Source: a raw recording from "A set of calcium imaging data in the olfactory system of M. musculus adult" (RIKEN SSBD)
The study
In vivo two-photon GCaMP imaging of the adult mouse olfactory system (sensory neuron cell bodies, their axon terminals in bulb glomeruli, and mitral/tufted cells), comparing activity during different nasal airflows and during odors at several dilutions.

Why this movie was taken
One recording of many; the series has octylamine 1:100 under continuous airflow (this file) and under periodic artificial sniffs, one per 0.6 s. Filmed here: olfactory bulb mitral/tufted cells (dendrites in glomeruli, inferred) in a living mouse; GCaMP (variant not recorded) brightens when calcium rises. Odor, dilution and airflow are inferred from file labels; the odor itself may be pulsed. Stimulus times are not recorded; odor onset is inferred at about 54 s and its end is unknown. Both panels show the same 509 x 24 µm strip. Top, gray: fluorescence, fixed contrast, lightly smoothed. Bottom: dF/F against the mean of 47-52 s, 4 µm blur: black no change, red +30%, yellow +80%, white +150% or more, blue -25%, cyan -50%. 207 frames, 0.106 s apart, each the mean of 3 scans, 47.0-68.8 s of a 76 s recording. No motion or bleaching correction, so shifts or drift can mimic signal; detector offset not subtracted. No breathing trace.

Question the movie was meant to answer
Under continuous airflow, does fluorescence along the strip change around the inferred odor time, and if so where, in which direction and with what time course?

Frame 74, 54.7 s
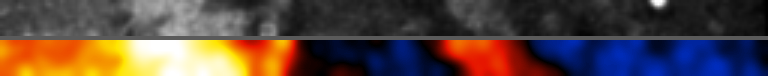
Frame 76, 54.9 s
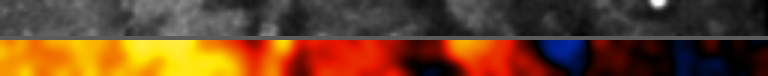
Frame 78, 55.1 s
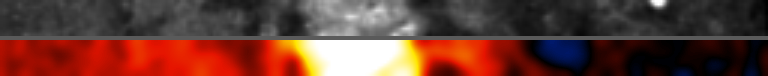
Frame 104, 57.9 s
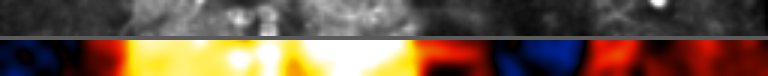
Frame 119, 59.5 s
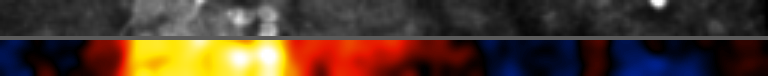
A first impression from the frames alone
Small patch suppressed once per cycle, in antiphase with a glomerulus about 200 µm away. Seen: the patch stays about 5-15% low through most of the response, dips most near first-glomerulus peaks (clear at 57.9 and 59.5 s), returns toward reference in troughs, and rises to +10-15% when the rhythm stops at 60.7 s. Its edges are sharp and its neighbours do not share its time course. The notes find the low patch again in a continuous repeat. Known: periglomerular, short-axon and granule cells can mediate inhibition within and between glomeruli. Inference: this looks like selective, cycle-by-cycle inhibition of a target about 200 µm away, rather than a surround that weakens smoothly with distance. Direct odor inhibition of its own receptor neurons is an alternative.

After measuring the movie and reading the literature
One glomerulus dips as another fires
In one strip of a mouse's smell centre, a single small patch of output-neuron tissue became dimmer during the odor in all four recordings, and in both recordings with steady airflow it dimmed with each pulse that brightened a patch about 250 µm away; the cause was not tested.

The cause first: whether this patch is inhibited by other glomeruli, or loses its own input, could not be tested. No recording of receptor terminals in this field, no drug and no isolated stimulation is available. What follows concerns one patch, one partner glomerulus and four trials of apparently one field.

Seen: during octylamine a patch about 25 µm wide is low in four of four trials, by 14.5% in the main movie and 15 to 34% in the others. A later reference window changes this to 11, 17, 35 and 15%. Under continuous airflow it also flickers at the 0.6 s pulse period, opposite to a glomerulus about 250 µm away: -171° and r -0.91 in the main movie, -167° and -0.83 in its repeat, with the patch lower at the glomerulus's peak in 16 of 16 cycles over the two trials. Tissue shift, detector sag, saturation and black-level clipping do not account for it. Averaging three scans limits timing to about 0.1 s but cannot turn a peak into a dip.

Against a simple story: under periodic airflow the antiphase is absent in two of two trials. The patch stays low while neighbours rise, but what rhythm remains follows those neighbours (r 0.87, 0.86). In one of these trials it first rises by 28% before falling. Nor is the dip private. At the first pulse in both continuous trials every column to the right falls, further than the patch itself, and that tissue is lower at the glomerulus's peaks in six of eight cycles. The neighbours then rebound; the patch mostly does not. Missing excitation may be what singles it out.

In continuous trials the fall begins within 0.1-0.2 s of the first glomerulus's rise and before the bright central one moves, and the first glomerulus alone predicts half the variance across trials. I favour inhibition from early-responding glomeruli at about 55%. The source is not identified; the far-left region rises almost as early. Direct suppression of receptor neurons remains the main rival, since PMC8059884 found suppressed calcium nearly always paired with suppressed glutamate input.

The nearest paper I opened, PMC12236928, shows early glomeruli suppressing the output of later ones. What is left is an instance: a repeated antiphase pair under steady airflow. The probable source paper and the closest title, Economo 2016, could not be read, so even that may be in print.

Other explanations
1. Octylamine directly suppresses the receptor neurons feeding this glomerulus, pulse by pulse (about 25%). For: PMC8059884 found suppressed M/T calcium nearly always paired with suppressed glutamate input; a pulsed suppressor would give the same cycle-locked dips. Untested: no receptor-terminal movie. The wide first dip fits a circuit effect better but does not exclude this.
2. Tonic suppression plus the patch's own late excitation, half a cycle after g1 (about 15%). For: neighbours lag g1 by about 86-98°, late maxima pass baseline, and right-hand tissue adds to the fit. Against: in continuous trials the first move is downward, at g1's rise.
3. Loss of the patch's airflow-driven tone. In periodic trials the change vector is nearly opposite to the patch's own rhythm (-75° against 85°; -127° against 6°), so those trials cannot tell this from inhibition. It cannot make the continuous antiphase, where there is hardly any baseline rhythm.
4. Motion, focus or detector sag (about 3%): blob-edge and shift controls, checks.
5. Blood-related darkening (about 2%): not tested directly; 0.6 s cycles and an 11 µm edge speak against it (inference).

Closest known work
Nearest opened: PMC12236928, preprint (passages). Same: M/T cells of later glomeruli are suppressed by earlier ones, from about 30 ms and for over 180 ms. Differs: optogenetic probing within a sniff. Left as new: a pulse-by-pulse antiphase pair over successive odor pulses under steady airflow, lost under pulsed airflow, in one patch.
- PMC6597857 (passages). Same: phasic inhalation-linked suppression in GCaMP6f, 9% of mitral and 2% of superficial tufted responses. Differs: somata, 0.25 Hz, no paired glomerulus.
- PMC8059884 (passages). Same: suppressed glomerular M/T calcium. Differs: points to reduced glutamate input, against my favoured cause.
- PMC6367436 (passages). Same: sparse inhibition independent of distance up to 1 mm, plus weak broad inhibition. Differs: spikes, optical stimulation.
- PMC11908152 preprint (passages). Same: suppressed M/T glomeruli grow with excitation. Differs: concentration series, no phase.
- PMC3610170 (passages): no such antiphase in passages seen.
- Not open: Economo 2016 PMC6474342, selective inhibition among glomeruli, perhaps nearest by title; Diaz-Quesada 2018 PMC5830510. Either may already show this.

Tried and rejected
Rejected by measurement: tissue shift, detector sag and saturation, black-level clipping and choice of F0, g2 as trigger in continuous trials.
Could the processing have made it? Each frame averages 3 scans, 0.106 s, so a 0.6 s cycle has about 6 samples; this sets the timing limit at about 0.1 s but cannot invert a phase. Light smoothing and scattered light from bright g1 or g3 would add in-phase signal, not a dip; spread could widen the zone into the dark gap. Offset not subtracted shrinks percentages. The 24 µm strip crops the patch, so its full outline and whether it is one glomerulus are unknown, and unimaged glomeruli may drive it. Native 28 Hz scans were not available.
Came out against the reading: periodic antiphase absent; wide first dip and partly shared timing; initial rise in Oca_23. With one patch, the claim is not extended to other glomeruli. Subtracting the extrapolated sniff rhythm gave changes opposite to g1, but rival 3 predicts the same, so no weight is given. One script failed and was corrected.
My first version gave 'nine of nine' using only the following trough and omitted that the right side was lower in 6 and 7 of 9 cycles by that measure; the count is now against both troughs. It also put g2's full engagement at 0.6 s or more; g2's start is 0.3-0.4 s after g1.

